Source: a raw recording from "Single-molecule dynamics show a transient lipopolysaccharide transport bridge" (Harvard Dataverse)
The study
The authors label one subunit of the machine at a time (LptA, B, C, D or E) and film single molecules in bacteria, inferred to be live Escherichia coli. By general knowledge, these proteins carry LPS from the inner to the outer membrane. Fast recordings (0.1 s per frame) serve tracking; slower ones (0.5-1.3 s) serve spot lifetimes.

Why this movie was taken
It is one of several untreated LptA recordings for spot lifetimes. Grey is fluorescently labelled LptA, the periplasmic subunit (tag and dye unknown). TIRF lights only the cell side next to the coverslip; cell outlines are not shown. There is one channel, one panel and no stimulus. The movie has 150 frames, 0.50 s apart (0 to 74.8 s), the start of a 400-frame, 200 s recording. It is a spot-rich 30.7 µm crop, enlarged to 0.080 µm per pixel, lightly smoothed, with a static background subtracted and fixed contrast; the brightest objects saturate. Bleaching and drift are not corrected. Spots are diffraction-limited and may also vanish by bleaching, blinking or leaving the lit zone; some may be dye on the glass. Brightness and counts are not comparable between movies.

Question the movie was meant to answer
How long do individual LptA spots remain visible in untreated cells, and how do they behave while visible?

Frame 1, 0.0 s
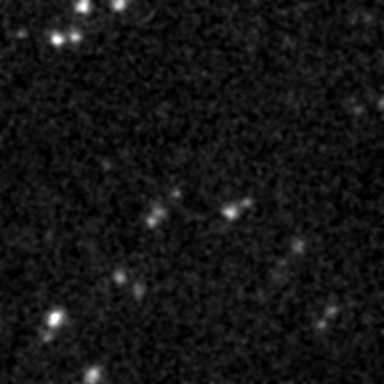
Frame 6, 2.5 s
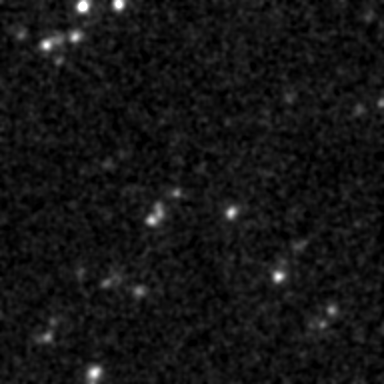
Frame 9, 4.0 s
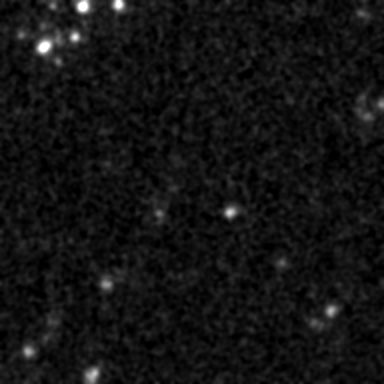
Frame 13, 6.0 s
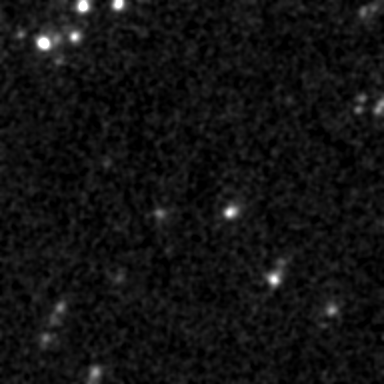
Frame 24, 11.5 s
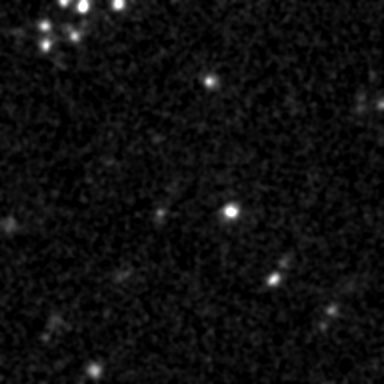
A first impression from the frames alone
LptA returns to positions it has already left. My earlier tally put 25 of 91 longer arrivals within 0.24 µm of an emptied site, against two or three expected for displaced positions, and a second untreated LptA recording showed the same excess. Inference: docking partners such as LptD/E or LptB2FG-C may stay in place and take up LptA repeatedly, so the site would outlive its occupant. Blinking, faint spots near threshold and the narrow shape of cells could produce part of the excess.

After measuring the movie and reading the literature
Most LptA 'returns' lack a proven dark gap
Fluorescent LptA spots seem to reappear where earlier spots ended far more often than chance, but only 6 of 168 arrivals passed a strict test that the earlier spot had truly gone (3 expected by chance), so most apparent returns look like spots that merely dimmed.

LptA is the periplasmic piece that links the inner- and outer-membrane halves of the LPS transporter. If its partners stayed put and took up one LptA after another, new spots should light up where old ones went out. The first reader proposed this. The decisive tests, an immobilised-dye control and a second colour, cannot be run on these data, so the cause below is inferred.

The raw pattern is real. In the main movie 71 of 152 longer arrivals begin within 0.24 µm of an earlier track's end, and three further LptA movies give 37-46%. The control used at first was too lenient: 4% becomes about 18% when displaced positions must fall in spot-occupied areas. An excess remains, sharply peaked below 0.16 µm. LptC shows a raw excess too.

Were the sites empty in between? Mostly this could not be confirmed. During twelve main-movie gaps the median signal sat at the detection threshold. Requiring four dark frames after departure and four before arrival, LptA returns in four movies fell from 83 (19.5 expected) to 6 of 168 arrivals (3.0 expected), or 20 of 273 (10.2 expected) by a looser rule.

Those rules also discard true returns, so I calibrated them inside cells. Of injected true returns scored as returns, 79 of 116 pass loosely and 40 of 116 strictly. Of false returns from simulated emitters that flicker but never leave, 102 of 660 and 3 of 660 pass. The observed excess passes at 15% and 5%, much closer to flicker. Between 0 and 23% of the excess would then be genuine, or about 30% if chance pairs set the pass rate. Flicker is shown to be sufficient, not shown to be the actual cause.

Several measurements go the other way. The loose-rule excess is significant (P 0.004). The strict pass rate exceeds that of simulated flicker. Bright spots also give a raw excess (32 against 11), although it does not survive verification (8 against 6.7, or 3 against 1.7). Many fixed-site gaps looked dark, with recurrence at 15 of 39 in-cell sites against 1 of 18 isolated ones, but without a density-matched control. Isolated spots returned in 0 of 32 cases, too few to judge blinking. LptC keeps a stronger verified excess, driven by one crowded colony, so a real remainder would not point to LptA docking in particular.

The spot-rich crop, smoothing and fixed contrast may add to the raw tally. The source paper could not be opened; its record mentions no site recurrence. The nearest paper opened places LptD around the whole cell periphery. I found no report of LptA site reuse. Most of this finding is best treated as a tracking artefact, with a small remainder undecided.

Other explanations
1. Repeated docking at a lasting partner site. For: loose-rule excess 20 against 10.2, gaps up to 46 s with no single timescale; a clean case at frames 28 to 35, x 318, y 326, 0.03 µm apart. Against: strict 6 of 168 against 3.0; amplitude at least 55 gives no significant excess; LptC shows equal or stronger verified excess. Its share of the raw excess is at most 23-30%, shared with rivals 2 and 4. About 10%.
2. Full dye blinking. For: the three shortest gaps have smallest displacement and best matched brightness. Against: isolated spots returned in 0 of 32 cases, but in-cell 7 of 171 is not different (P 0.60), so this neither supports nor excludes it. About 35% as the source of verified cases.
3. Narrow cells (chance): 18-24% recurrence, about half of verified returns.
4. Leaving and re-entering the lit zone, slight motion, or neighbours masking the dark gap: not separable.
5. Drift or repeated frames: excluded.
6. Processing: the movie is a spot-rich crop, smoothed, clipped at black and enlarged 2x. Cropping to crowded areas raises chance recurrence; smoothing merges neighbours; fixed contrast sets the threshold. These could contribute to the raw tally and cannot be undone here. No time averaging or projection was used for the tracks.

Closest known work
PMC11898776 is the nearest paper opened (matching passages): LptD-Halo lies around the whole E. coli periphery and docking points in the outer membrane do not appear limiting. Same: Lpt machine and docking sites. Differs: no LptA recurrence or gap analysis. What is left as new here is only a caution about counting returns.
PMC10842706 (tried, not openable): source paper; transient Lpt bridge, from its title.
PMC11912417 (listing only): immobile LPS and OMPs; would make lasting sites plausible.
PMC7536177 (listing only): blinking causes overcounting in PALM; same family of artefact.
PMC5419744 (listing only): polymerase exchange at a replisome, another machine, in vitro.

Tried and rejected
Free-displacement control: too lenient. Fixed-site episodes: 15 of 39 in-cell sites against 1 of 18 isolated sites recur in the main movie, favouring reuse at face value, but density differs and there is no chance control. Whole-gap darkness: 11 LptA pairs against about 6.3, excludes intermediate occupants too. Amplitude matching: median |ln ratio| 0.35 same-site, 0.33 elsewhere; uninformative. Longer dark requirement (6 or 8 frames): 9 against 6.6 and 4 against 5.2. LptC is not a negative control: it recurs too. First injection test crashed; rerun with preselected departures (true returns 93 of 192 strict, 163 of 192 loose; off-cell flicker 96 of 115 raw, 25 loose, 0 strict) and then in cells without preselection. Simulated flicker was chosen, not fitted, so it shows sufficiency only. The axis-jitter null is approximate without outlines.

